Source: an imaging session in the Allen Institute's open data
# A brain–computer interface that a moving brain could beat

Halfway through this session, the rule linking a patch of motor cortex to a water spout was turned upside down. The mouse missed 12 of 28 trials and then succeeded 39 times in a row. It looks like a circuit learning to reverse its output within minutes.

The neurons show little sign of having done so. The active ones largely kept their place in the trial, and their changes bore no overall relation to what the new rule asked of them. Two other things favoured the mouse. On most trials of the streak its brain slid far enough to carry a few recording sites out of the image, which drove the spout forward. Later, the whole field brightened, which also suited the new rule.

Behind this lies a circuit strongly governed by what the animal is doing. It brightens during effort and dims as the mouse drinks. It also holds a few cells that burst for seconds at a time when the mouse is still, and quieten when it stirs.

## The circuit and the experiment

Layer 2/3 of the primary motor cortex combines input from other cortical areas and the thalamus, and excites the layer 5 neurons that carry commands out of the cortex. Here its upper part was imaged, 125 µm deep, in an 11-month-old female mouse whose excitatory neurons made the calcium indicator jGCaMP8s. Fluorescence was read about 19 times a second from 239 sites. Leaving out tiny, overlapping and edge sites gives 196 presumed cells.

On each trial the spout withdrew, a tone sounded, and the head-fixed mouse had 10 seconds to bring the spout 10 mm closer. A lick then released water. The spout advanced whenever a control signal drawn from the fluorescence passed a threshold. In the usual version of the task, one neuron supplies that signal. Mice learn to raise its activity within tens of trials, while most of its neighbours change little (Daie and colleagues, 2026, bioRxiv preprint, PMC12991118).

This session instead used a weighted mixture of the whole population. The weights are not on record, but the times when the signal crossed threshold allow an estimate. Some sites pushed the spout forward and others held it back. The weights in the two main blocks were about as opposite as the precision of the estimate could show (correlation −0.65), so I call them the first rule and the reversed rule. The threshold was also reset between them.

The session ran through four minutes of rest, 59 trials under the first rule, a brief retry of that rule, a minute of rest, and 67 completed trials under the reversed rule. The mouse's earlier training is unknown. No pupil or body recording was available, so stillness and effort are inferred from the displacement of the brain.

## 1. The same slow brightening went with failure under one rule and success under the other

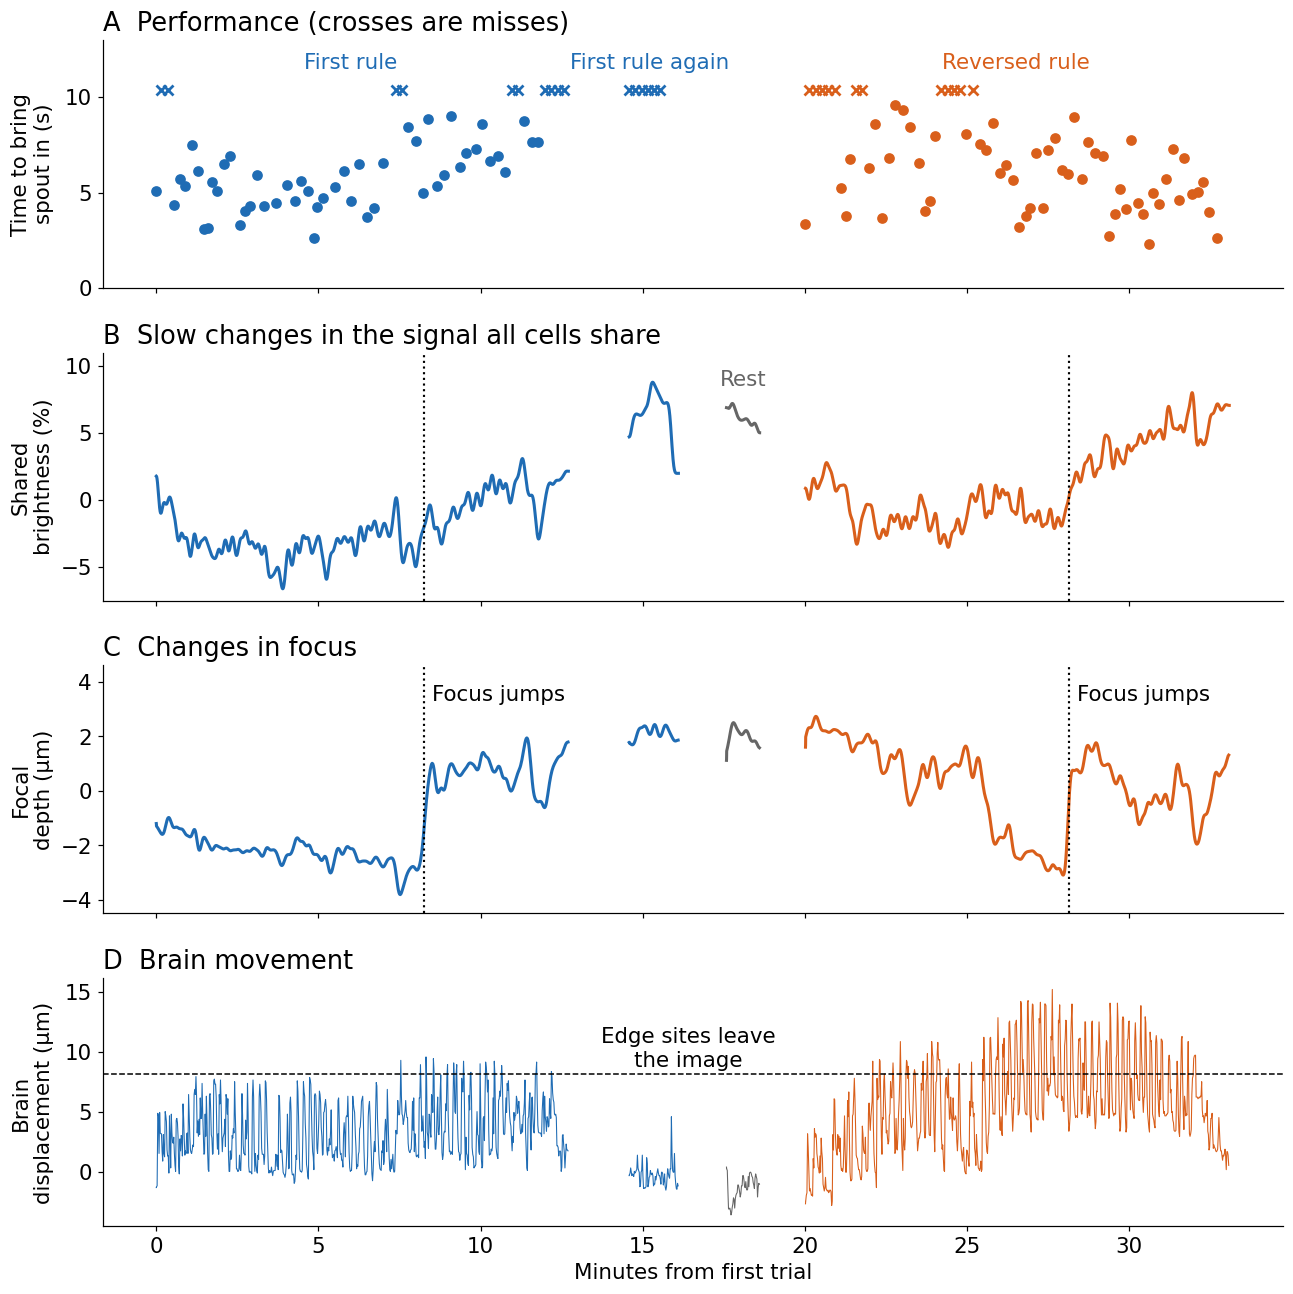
Under the first rule the mouse started well and got worse. It earned 28 of the first 30 rewards, with a median trial lasting 5.1 seconds, but only 3 of the last 9. On the retry it missed six in a row. Under the reversed rule it earned 18 of the first 30, with a median of 8.5 seconds including misses, then all of the next 37, with a median of 5.6 seconds.

The cells shared a slowly varying glow, measured here as the mean of the least active half of them. Much of this shared signal probably comes from neuropil, the mesh of axons and dendrites around the cell bodies. It rose by about 4% from early to late trials under the first rule, and by nearly 6% under the reversed rule.

A brighter field before a trial predicted a slower spout under the first rule (rank correlation −0.54). Under the reversed rule it predicted a faster one (+0.43), counting only moments when every site was in view. These relations rest on just two slow trends, but they fit the estimated weights. The weights did not quite cancel, so a general rise in brightness worked against one rule and for its opposite.

Part of the rise may be optical. In both blocks it took off about eight minutes in, when the focal depth jumped by 3 to 4 µm, probably a refocusing. Under the reversed rule the field gained 3% within 40 seconds of that jump.

The field then went on brightening, and my guess is that this remainder reflects waning engagement. The field was brightest when the mouse was idle. The last three rewards drew only one to three licks each, against a median of 16 for that block. On one final trial the spout arrived and the mouse did not lick at all.

## 2. Movement of the brain drove the spout

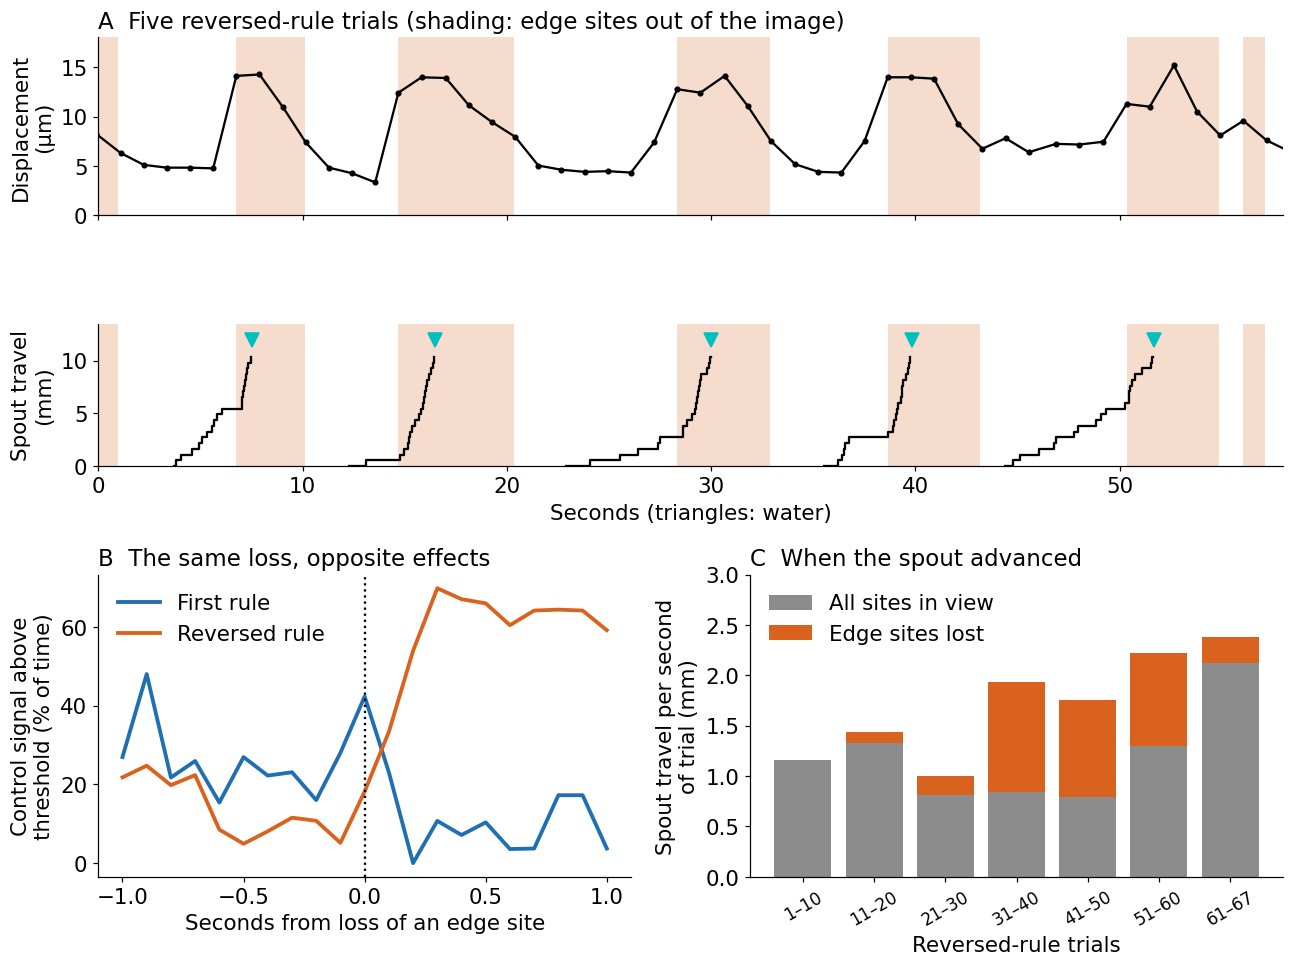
The brain lurched sideways in the image as rewards approached, by about 4 to 7 µm on average. The microscope followed by moving its recording sites roughly once a second. Once the total displacement exceeded about 8 µm, up to four sites at the border left the image and returned no value. The control signal behaved as though they had gone dark.

Under the reversed rule these sites held the spout back, so losing them released a brake. Across 53 such losses, the control signal went from being above threshold 10% of the time to 65%, with the jump complete in about 0.3 seconds. Under the first rule, 15 losses had the opposite effect, taking it from 23% to 7%. That change of sign is what a missing input to a reversed readout predicts. Somewhat smaller lurches that lost no site raised the signal modestly under both rules, from 8% to 27% under the reversed one, so movement also helped a little by other routes.

The winning streak began as these losses became routine. They occurred on every one of reversed trials 31 to 50. They took up 21% of the time available and accounted for 56% of the spout's travel. The spout moved at 4.8 mm per second while sites were missing and at 1.0 mm per second otherwise. The latter was no better than the 1.1 mm per second of the first 30 trials.

Whether the mouse learned to exploit this is uncertain. On rewarded trials its lurches grew only from 5.4 to 6.5 µm, but they became more dependable: counting misses, the average nearly doubled. The brain's position between trials also moved from 2.5 to 5.9 µm, bringing the border within easier reach. A change in posture could have done this, deliberately or by accident.

Nor does the loophole explain everything. In the last seven trials the lurches shrank and only 11% of travel came during losses, yet the spout moved at 2.2 mm per second with all sites in view. This was when the field was at its brightest for the block, but a late neural improvement cannot be excluded.

## 3. Effort brightens the field and water dims it

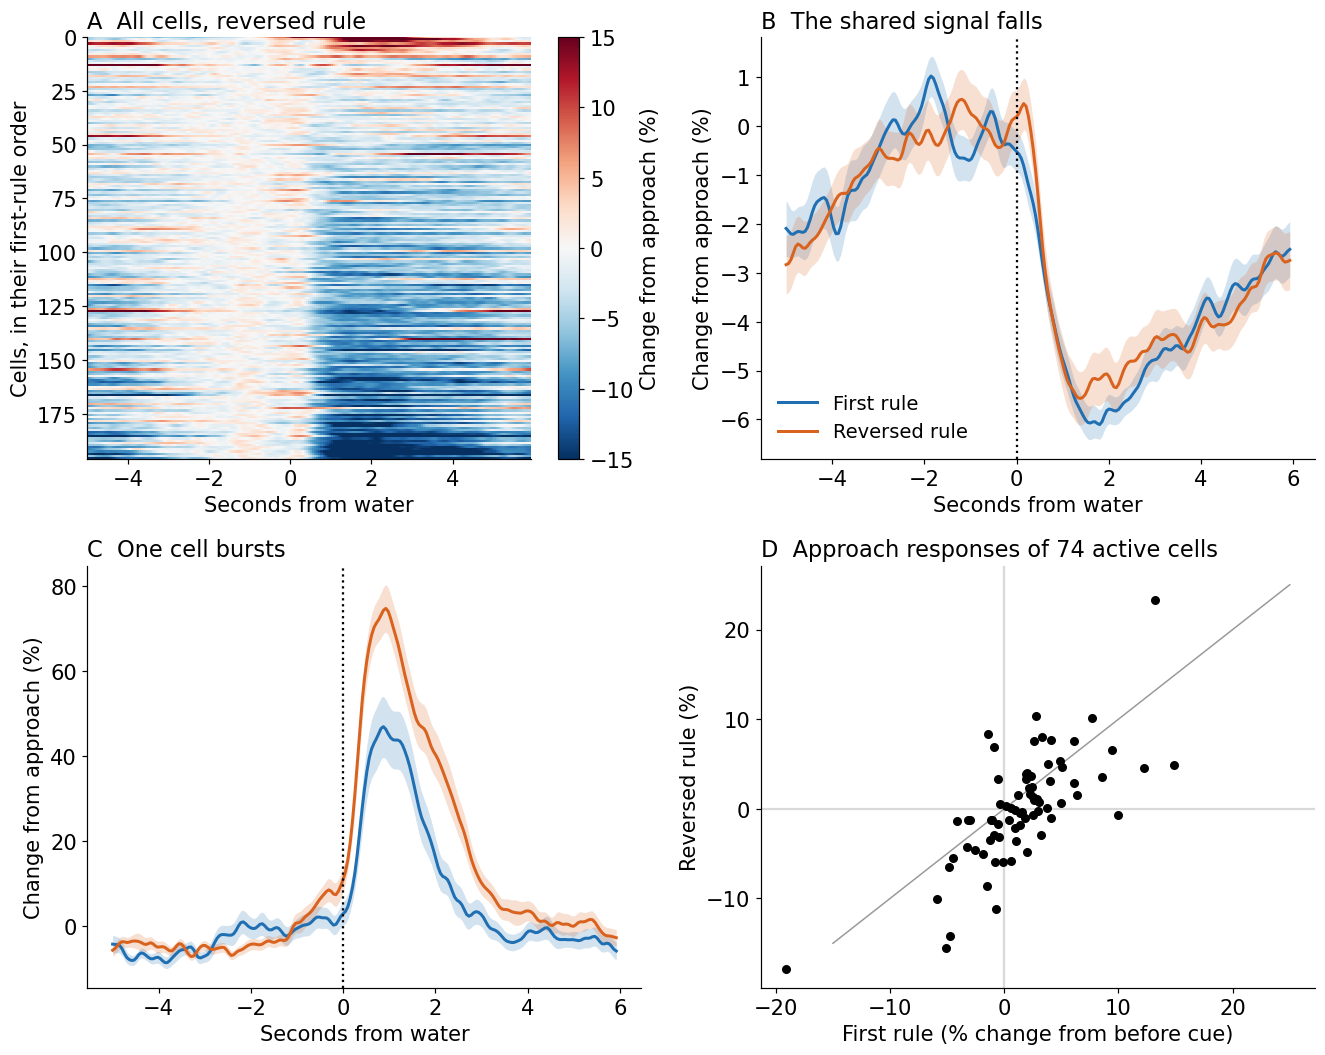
The circuit went through the same cycle under both rules. The shared signal rose by about 2% in the second after the tone, though not on trials that followed a miss. During the approach, the last two seconds before water, 147 of the 196 cells were reliably brighter than before the tone and only 8 were dimmer. The median rise was 4%, some of it recovery from the previous drink.

Water reversed this. Compared with the approach, 163 cells dimmed and 9 brightened, with a median fall of 6%. The shared signal fell after 98 of 102 rewards. It was halfway down by 0.6 seconds, reached its low point between 1.3 and 1.8 seconds, and had recovered only halfway by 5 to 6 seconds. The bout of licking lasted about 2 seconds. This part of motor cortex was therefore at its dimmest while the mouse was still licking.

Displacement does not account for the fall. At similar displacements, the shared signal was about 3% above its running mean before water and about 3% below it afterwards. Cells also fired less: among the 74 clearly active cells, large calcium transients dropped from 1.5 to 1.1 per cell per minute.

Much of the fall is probably just the end of an effort. Eighteen lurches far from any reward came with a 4% brightening that then returned to baseline. Water went somewhat further, leaving 94 cells below their level before the tone and 31 above it. A plausible reading is that this patch is driven by limb or postural movements, which stop when the mouse drinks.

That cannot be the whole story. The field was brighter in stillness than during the average approach. When the mouse stirred during the opening rest, the field brightened briefly and then dimmed by about 8% for half a minute, with no task running. Blood may contribute, since changes in its volume can alter two-photon fluorescence by amounts comparable to activity signals (Yogesh and colleagues, 2025, eLife, PMC12119086). Shared changes of a few percent should not be read as pure firing.

## 4. Cells largely kept their roles when the rule reversed

If the circuit had solved the reversal directly, cells that now pushed the spout should have become more active during the approach, and cells that now opposed it less active. Instead, the pattern carried over (panel D above). With the shared signal removed, the approach responses of the 74 active cells correlated at 0.72 between the two rules. Their responses to water correlated at 0.87, a figure inflated by one exceptional cell. Repeated brain movement can mimic such stability, but large calcium events alone still gave about 0.7 for both, leaving that cell out.

Individual cells did change, 16 of them by more than trial-to-trial scatter would suggest. But the direction of change was unrelated to a cell's roughly estimated weight (correlation −0.03). One of the most heavily weighted cells raised its approach response from 3% to 10%, just as the new rule demanded. Another, also weighted in the spout's favour, went from +3% to −3%, the wrong way.

Taken together, and leaving out the edge sites, the cells' activity during a trial leaned slightly towards the reversed rule in both blocks. That lean did not grow once it was being rewarded. One observation does favour learning: under the first rule, where the lean was unhelpful, it faded over the block. Performance was falling at the same time, however, and the baseline was drifting.

My guess is that the mouse kept using a familiar effort, which recruited a familiar set of cells. Thirteen minutes may be too short to find a pattern with some cells up and others down, particularly when a body movement already pays.

## 5. One cell bursts at water, and also when the mouse rouses

Against the general dimming, one cell stood out (panel C above). Its fluorescence peaked 0.9 seconds after water, 47% above its approach level under the first rule and 75% above under the reversed rule. Its average response was nearly three times that of the next strongest cell. It responded to 71% and 91% of rewards in the two blocks.

The cell did not follow the number of licks. It still rose by 51% to 76% on the last three rewards, when the spout registered almost none. It gave no burst on the final trial, when the spout arrived but drew no lick and so no water. Nor did it follow displacement, rising only 4% during lurches away from reward.

It is probably not a pure reward detector either. In the opening rest, with no task running, it lay almost silent for two minutes. Then the mouse stirred, and the cell burst to about 120% above baseline and stayed active for some 20 seconds. It may receive input tied to a particular mouth or face movement, or to sudden arousal. Behaviour was not logged during rest, so these cannot be separated.

That overlap did not extend to the population. Across active cells, the change at this spontaneous stirring was unrelated to the ordinary response to water (rank correlation −0.02).

## 6. A few cells are most active when the mouse does nothing

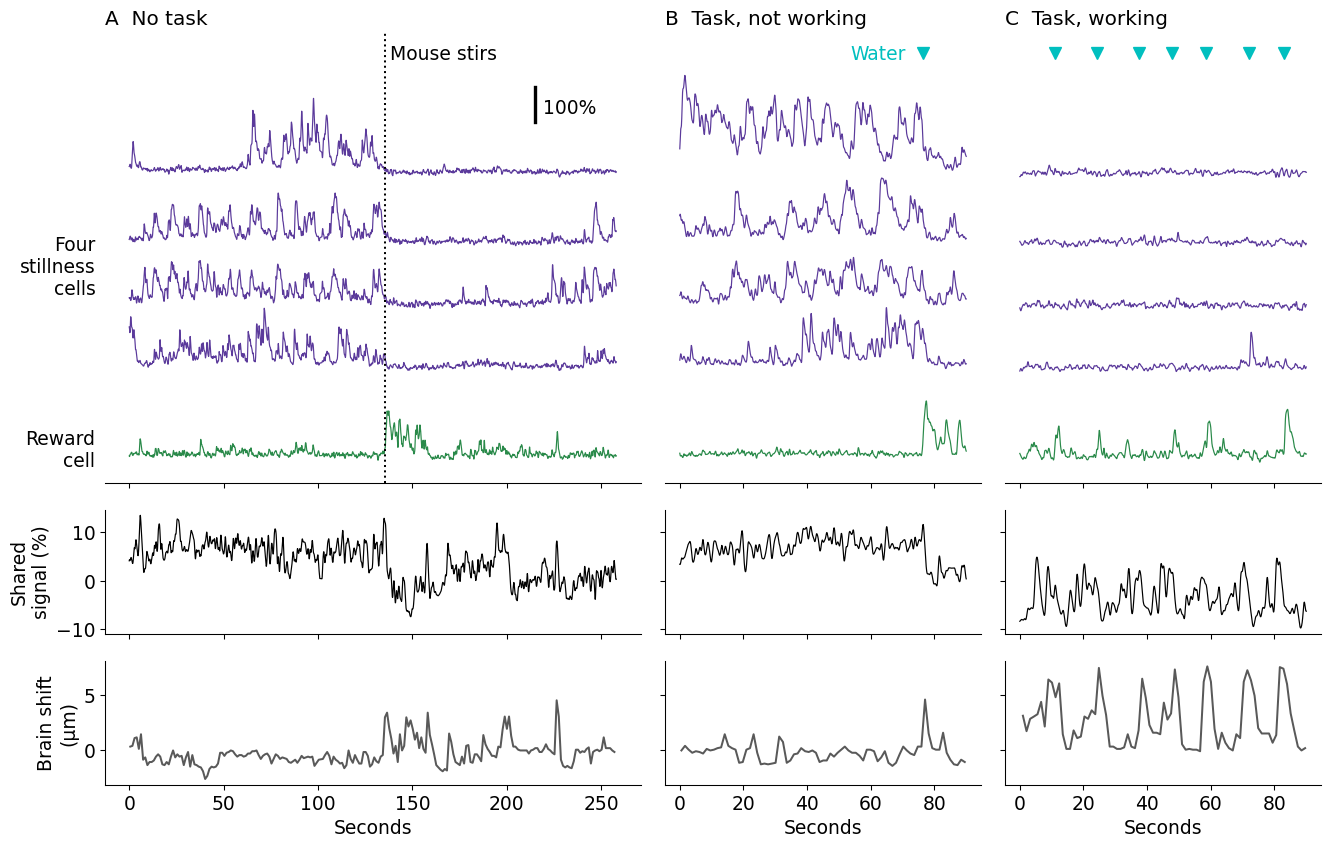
Some of the largest signals in the session occurred while the mouse was still. Nine cells were markedly more active in the first two quiet minutes than after the mouse stirred. The four clearest spent 31% to 45% of the quiet period in large calcium events, and under 2% of the following 80 seconds. Two of them burst together (correlation 0.74), in episodes 2 to 3 seconds long that recurred irregularly about every 7 seconds. They could be two parts of one neuron, although their recording sites showed no sign of overlap.

The failed retry, some 20 minutes later, gave an independent test. Tones sounded, but the brain barely moved. The nine cells were active 29% of the time, against 6% during the working blocks. The other 65 active cells showed no such difference, at 2% and 3%. The same four cells carried the effect, each active for 36% to 97% of the idle stretch. The other five did not repeat their earlier behaviour.

The idle stretch ended with an accidental experiment. On the seventh trial the control signal jumped on and stayed on, with no matching change in the cells, probably because the experimenter altered the readout. The spout arrived unearned and the mouse drank. The stillness cells subsided within seconds, the reward cell burst, and the shared signal dropped by about 6%. The focal depth barely changed, so the cells had not just slipped out of focus.

A weaker version ran through the task itself. The nine cells were active 2% to 3% of the time in the five seconds after water, and 10% to 14% of the time once more than 20 seconds had passed without it. Work did not always quieten them as it does in panel C: one of the four burst repeatedly for nearly two minutes of the winning streak.

A possible mechanism is known from other work. In mouse motor cortex, movement reduces the fluctuations of membrane potential seen in quiet wakefulness. This lowers the firing of some layer 5 neurons, while noradrenaline-dependent excitation raises the firing of others (Schiemann and colleagues, 2015, Cell Reports, PMC4451462). The eight layer 2/3 neurons recorded in that study did not change their mean rate. The present cells suggest that a small upper-layer minority, about 2% of those sampled, is strongly switched by state. That they depend on the large fluctuations of the quiet state is a guess.

## 7. Most cells rarely produce a large event of their own

Only 74 of the 196 cells, or 38%, produced at least ten clear calcium transients in 33 minutes. Modest changes in what counts as clear move that share between a quarter and a half. Another 58, or 30%, produced fewer than three. The traces are noisy enough to hide single spikes, so these cells need not have been silent.

Almost every cell nevertheless appeared to follow the task. Only 6 showed no reliable change at the tone, the approach or the water. With the shared signal removed, the count of cells brightening after the tone fell from 117 to 15, so the start of a trial acted mostly on the field as a whole. The approach divided the active cells more clearly, with 29 rising and 15 falling relative to their surroundings. Nearly half of the near-silent cells also rose or fell, however, so some of that division probably reflects the moving image.

My guess is that this sparseness left the interface open to outside influence. Many of its inputs offered few large events of their own, while all were exposed to the same changes in state, focus and position.

## What one session can say

In this one mouse, upper motor cortex followed a stable cycle of effort and drinking that survived a reversal of the reward rule. A few cells marked the passage between stillness and engagement. The recovery in performance was real, but brain displacement drove much of it, and a brightening that began with a change of focus accompanied the rest. The session gives little evidence that the circuit learned the new population pattern, and it cannot say whether longer training would have taught it.

